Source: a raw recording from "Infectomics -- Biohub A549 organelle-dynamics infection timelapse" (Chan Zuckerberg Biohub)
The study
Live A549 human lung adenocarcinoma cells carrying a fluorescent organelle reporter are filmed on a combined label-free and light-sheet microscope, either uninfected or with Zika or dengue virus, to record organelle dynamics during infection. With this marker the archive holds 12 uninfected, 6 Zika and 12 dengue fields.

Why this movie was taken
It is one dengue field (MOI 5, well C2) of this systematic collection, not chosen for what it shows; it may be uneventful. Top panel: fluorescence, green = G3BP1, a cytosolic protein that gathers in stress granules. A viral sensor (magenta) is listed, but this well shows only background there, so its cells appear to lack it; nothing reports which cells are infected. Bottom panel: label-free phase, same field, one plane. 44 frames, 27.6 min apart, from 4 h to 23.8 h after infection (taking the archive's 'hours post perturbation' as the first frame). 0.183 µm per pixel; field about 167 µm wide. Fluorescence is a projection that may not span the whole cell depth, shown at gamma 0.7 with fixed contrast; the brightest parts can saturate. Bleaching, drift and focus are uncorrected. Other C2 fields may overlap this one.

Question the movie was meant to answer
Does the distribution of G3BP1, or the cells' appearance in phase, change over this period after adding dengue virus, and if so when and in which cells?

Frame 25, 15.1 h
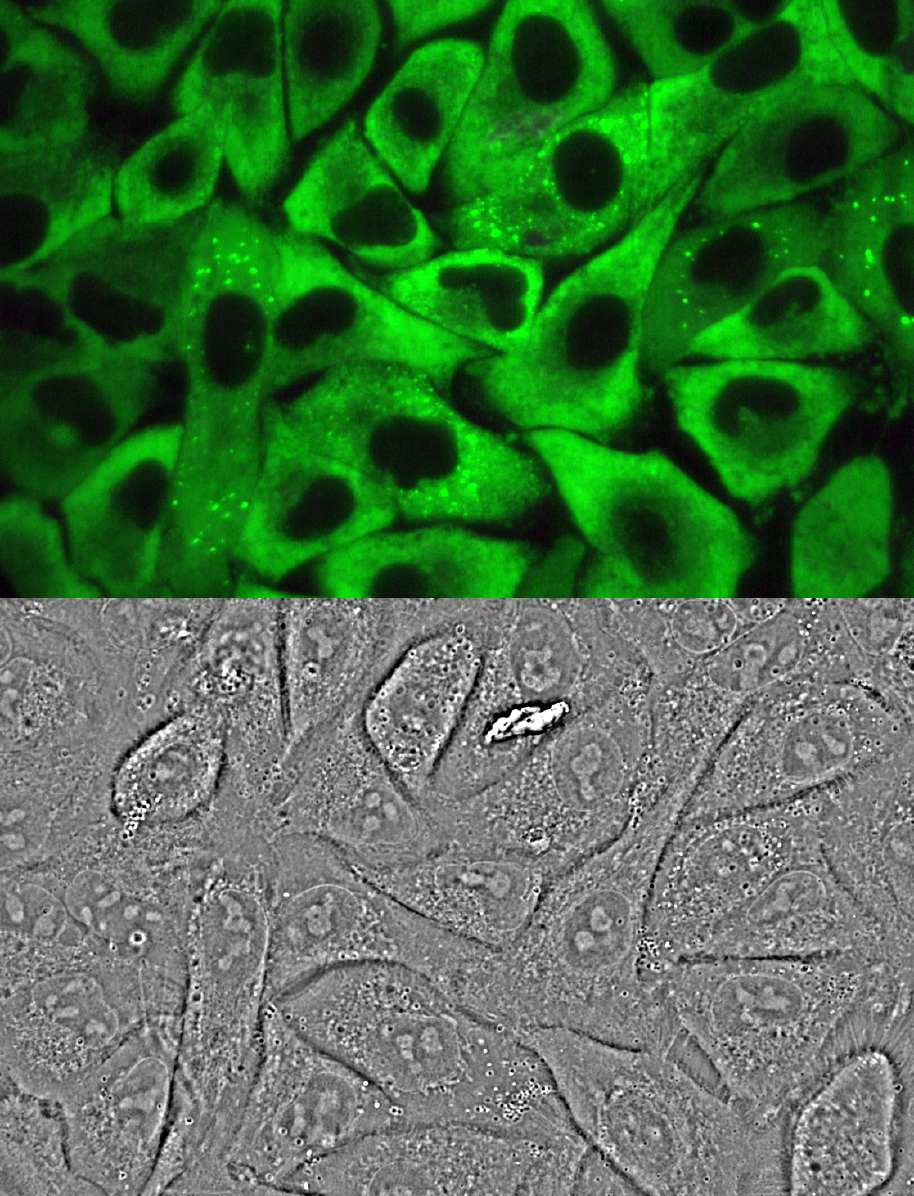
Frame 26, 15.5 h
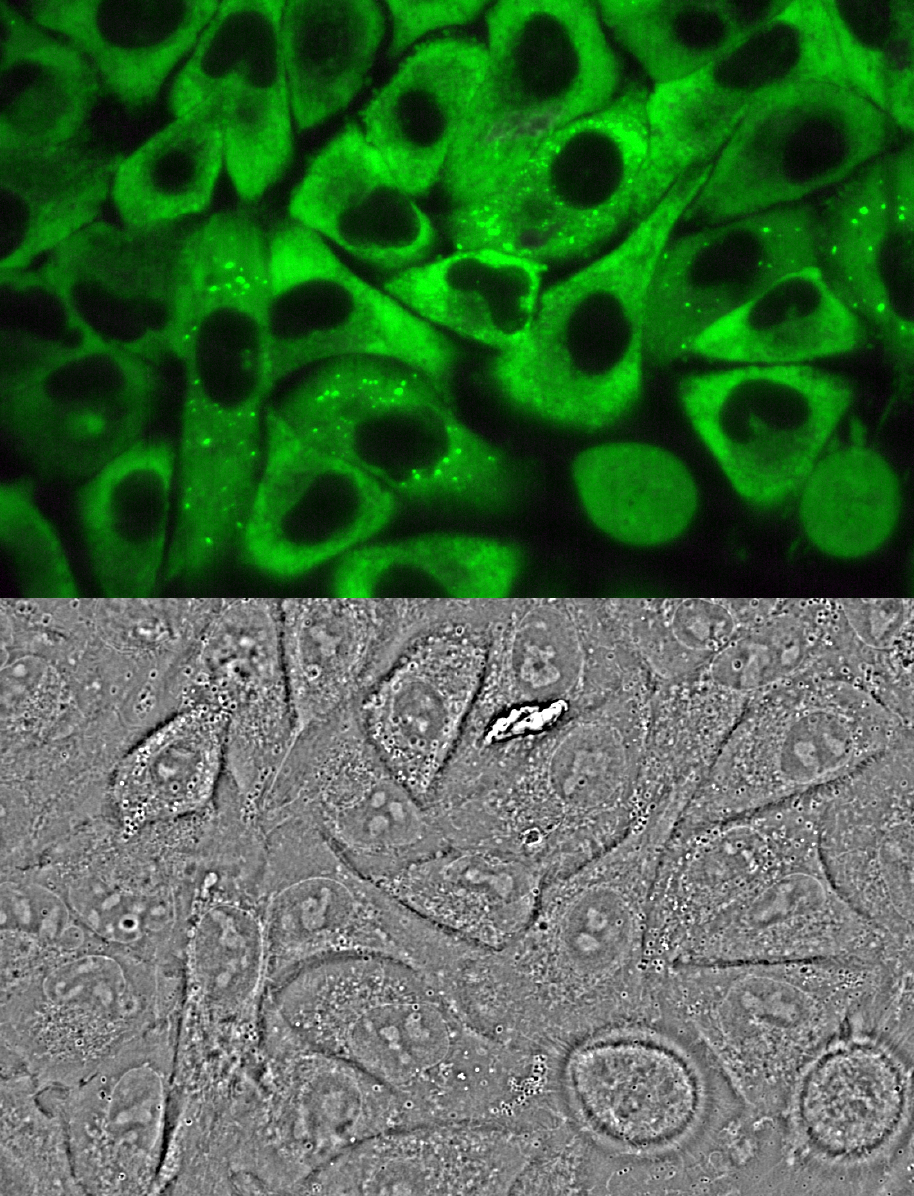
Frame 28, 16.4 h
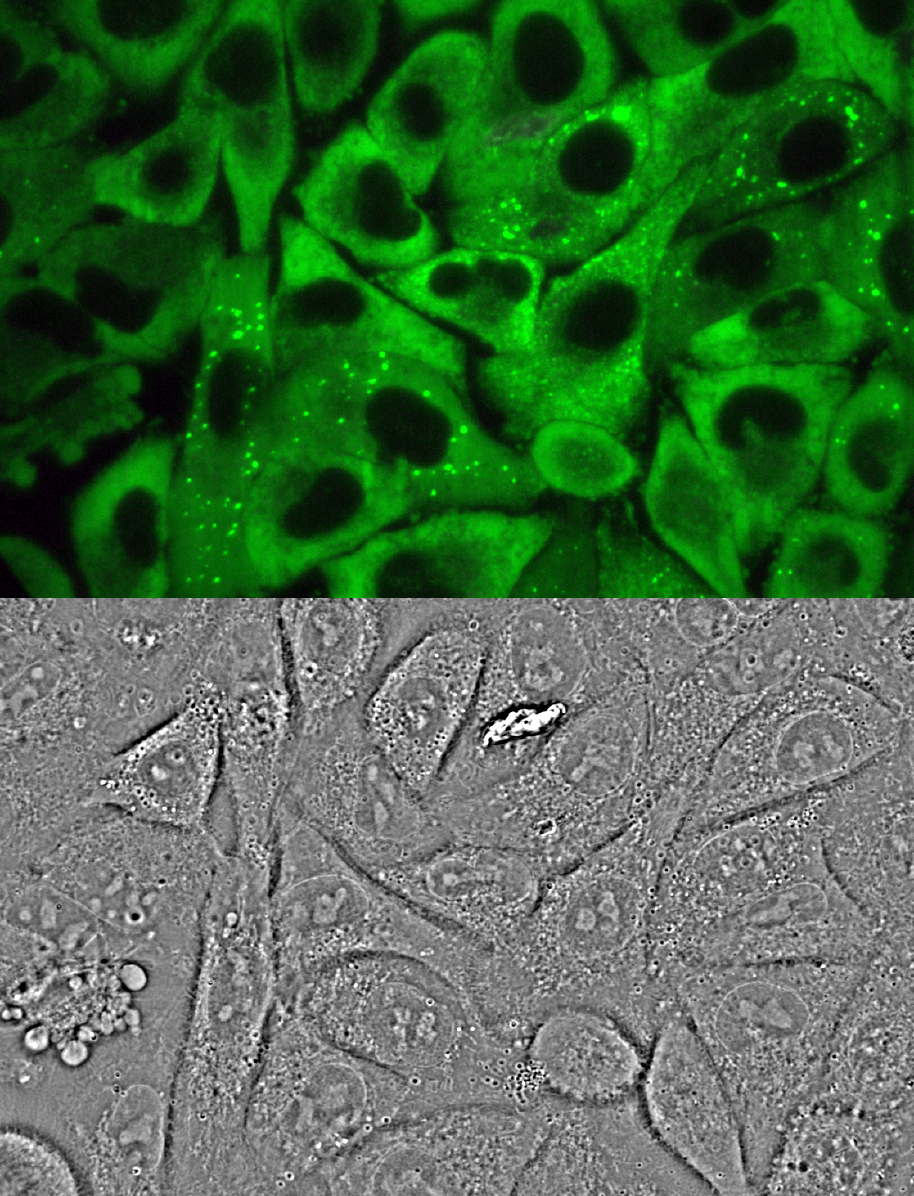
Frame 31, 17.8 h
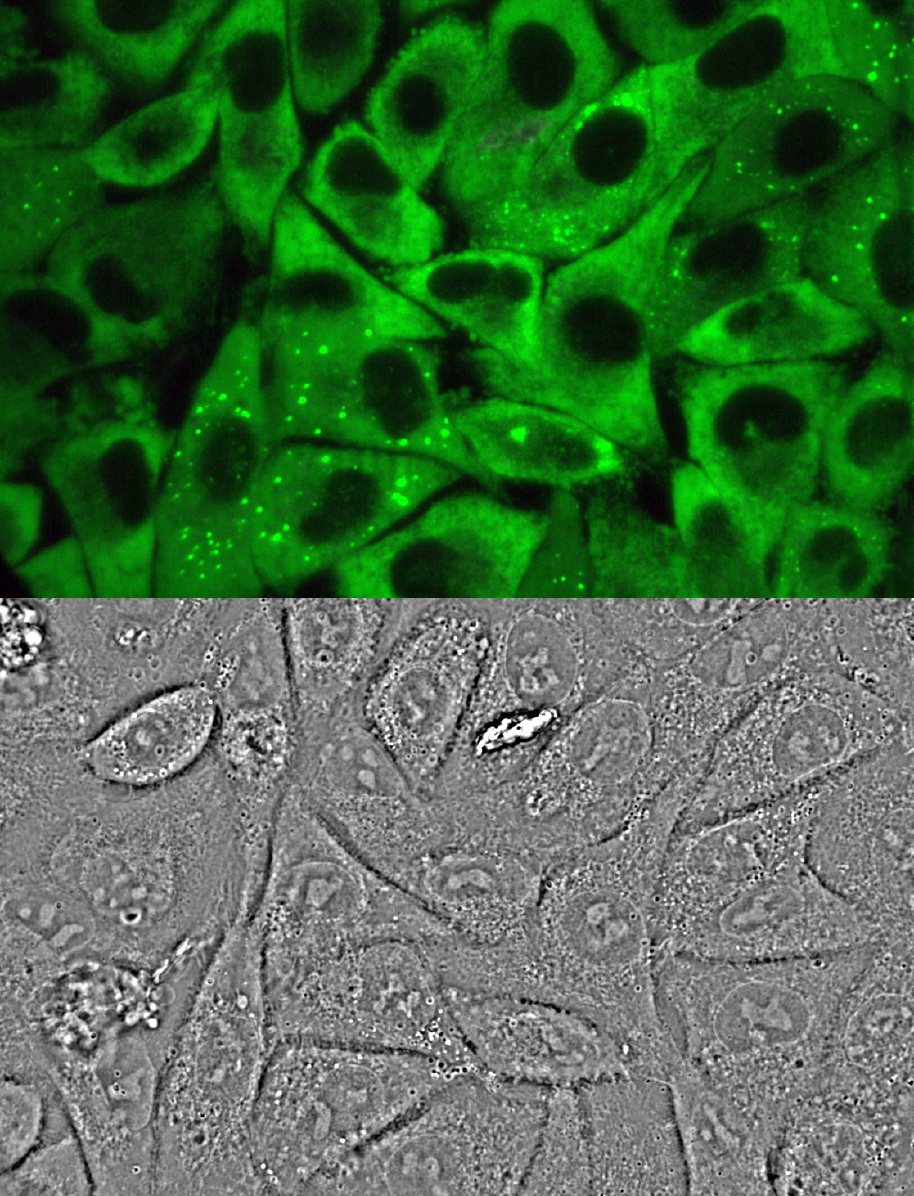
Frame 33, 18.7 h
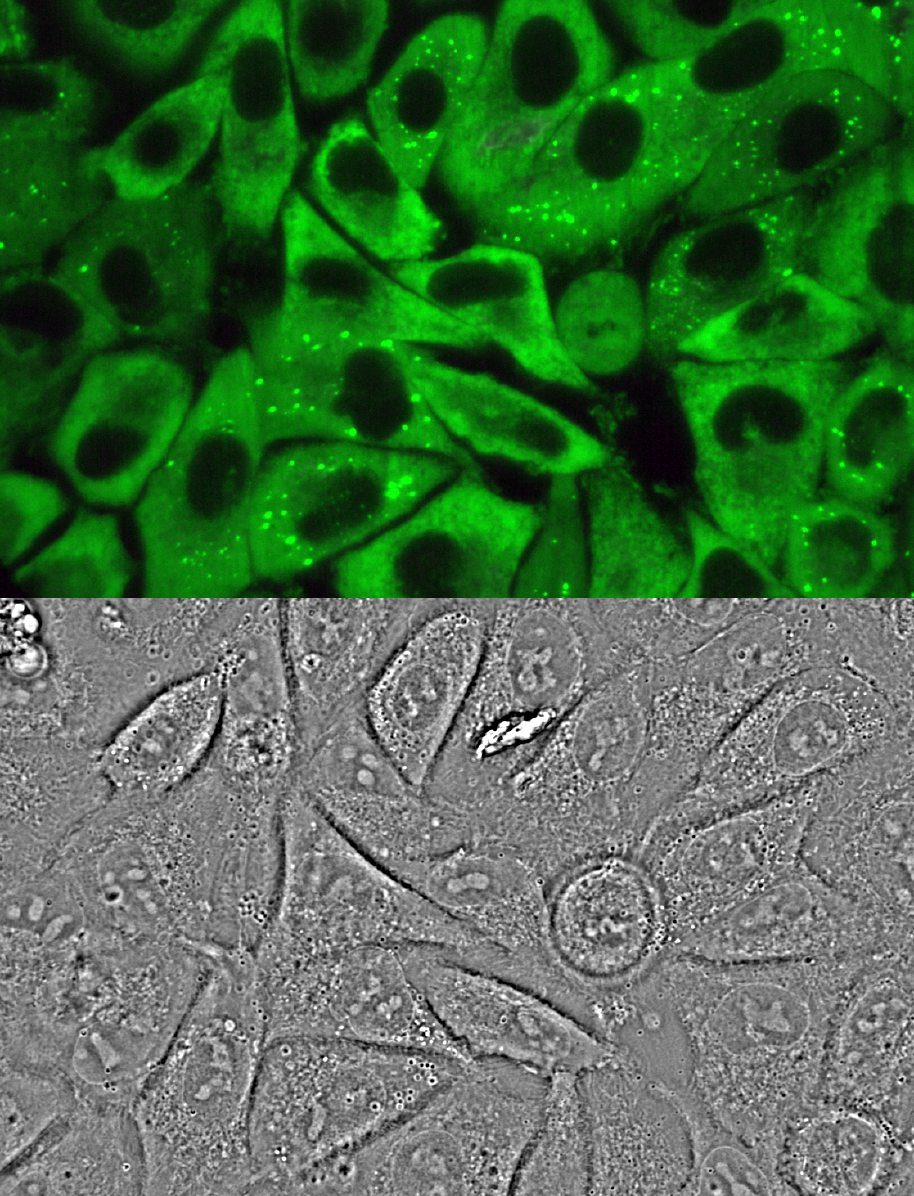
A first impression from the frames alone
One cell goes through a full stress-granule off/on cycle in about an hour, re-nucleating from fine puncta. Seen: puncta appear at 14.6 h, are clear foci at 15.1-16.4 h and fewer at 16.9 h. Nearly all are gone at 17.4 h. At 17.8 h many fine puncta return, and by 18.3-19.2 h they are fewer, larger foci. The notes recorded this last coarsening but missed the clearing before it. The lower central cell keeps sharp foci at 17.4 h, so a whole-field focus shift is unlikely. Known: stress granules cycle in hepatitis C-infected cells through PKR and GADD34 feedback. Inference: the fine-to-coarse restart looks like a new nucleation event rather than foci moving out of and back into the plane. If so, some apparently sustained episodes are trains of pulses that 27.6 min sampling blurs.

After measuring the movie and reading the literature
A dengue-exposed cell loses most granules, rebuilds them
In a dish given dengue virus, one human lung cell held G3BP1 granules for over two hours, lost most of them in one frame and then filled with tiny dots that became fewer and larger; a cell in another well showed a clearer version with a longer gap.

Needed tests that could not be run: raw z-planes, a granule and an infection marker, a translation reporter, faster filming. The available test, a rise in diffuse G3BP1 as foci vanish, was not met (0.398 to 0.388).

G3BP1 is spread through the cytosol until translation stalls, when it gathers into stress granules. Did one cell lose its granules and make new ones?

Mostly, yes. The flat cell beneath the debris gained fine puncta at 14.6 h, held coarse foci to 16.9 h, looked almost clear in its lower body at 17.4 h, and filled with fine puncta at 17.8 h that became fewer and larger. Light held in foci there went from 1.5% before onset to 8.4%, 5.8%, then 2.3% at 17.4 h, and back to 5.1% and 8.0%. But the rim around the nucleus fell only from 8.6 to 5.4%, so a full cell-wide off phase is not shown, and 'about an hour' covers only loss and return; the first episode lasted over two hours.

The projection could have helped produce the gap. It may not span the cell, and at 17.4 h the field is dimmer, the nuclear outline smaller and its edge softer. Blurring the next frame by 1-1.5 px gives the same contrast. Against this, the lower central cell keeps its foci, equally soft later frames show crisp foci, and coarse foci come back as many fine ones.

The stronger case is a cell in independent well C4: 9.5, 1.2, 1.5, 4.5 and 14% at frames 29, 31, 32, 34 and 40, with fine puncta before coarse ones. Thus 2 of 5 measured cells, chosen by eye, went on/off/on; one (cell B) pulsed once and later divided; two showed no clear off phase. Single pulses were seen by eye in 3 of 3 other dengue fields. The one uninfected field opened stayed essentially clear in sampled frames, save one rounded cell at the end.

That sustained episodes are hidden pulse trains is untested. So are infection of these cells, granule identity and PKR/GADD34 feedback.

The behaviour is of a known kind. A dengue paper I opened cites few sporadically oscillating granules in infected Huh7 cells, and a review describes hepatitis C cycles reversed by GADD34. The original was not available, and the record has no paper. What remains new is A549 cells and the fine-to-coarse restart in two cells.

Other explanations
1. Focus or slab shift exaggerates or creates the frame-30 gap in cell A (about 20%). For: dimmer field, smaller nucleus, lower edge slope, rim signal left, modest blur sufficient. Against: cell D keeps its foci, equally soft frames 33-34 show crisp foci, coarse foci are replaced by many fine ones, and C4 shows a gap of several frames.
2. Coarse foci fragment or disperse into unresolved clusters without full dissolution (about 25%; overlaps the main reading, not separable here).
3. G3BP1 condensates other than canonical stress granules, such as RNase L-dependent bodies (about 15%; independent of the cycling question; no second marker; this alternative is established knowledge, not a paper I opened).
4. Imaging or handling stress, or bystander signalling, rather than infection of that cell. Imaging stress about 10%: the one uninfected field opened stays essentially clear. Bystander response: cannot be excluded.
5. Bleaching, saturation or repeated frames: do not fit, because focal signal recovers and cells move continuously.

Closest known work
Nearest opened: PMC5225315 (Roth et al. 2017, passages read). It states that the authors previously found DENV-infected Huh7 cells have 'few sporadically oscillating SGs', while eIF3B staining in that study detected none. Same: dengue, and oscillation. Differs: Huh7 rather than A549 with live G3BP1.
PMC4996823 (review, passages read): Ruggieri et al. 2012, stress granules assembling and disassembling in HCV-infected, interferon-treated Huh7 cells, with GADD34 reversing eIF2alpha phosphorylation. Same behaviour, other virus.
PMC3873964 (Ruggieri 2012): attempted, not in the open collection; not read.
PMC6613768 (Zika and stress granules) and PMC8976915 (paracrine granules in bystander cells): openings only.
Left as new: A549 cells, and the fine-to-coarse restart seen in 2 cells.

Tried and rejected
Whole-field defocus as the sole cause: disfavoured, not excluded. Artificial blur: 2-3 px on frame 29 or 1-1.5 px on frame 31 mimics frame 30, which counts against a fully clear frame. Diffuse-signal rise: not met. Cell C: foci dim (2.0% at frame 26) and renew, with no clear off phase. C2_002001 cell: foci at 18-21, few at 22-24, again at 26-28, with plane changes; not counted. Untreated neighbour ROI, with no obvious foci, also drifts from 0.8 to 3.1% by frame 30, showing the method's texture floor. Field-wide foci density has a high floor and only shows the trend. A check returned nothing and was rerun.

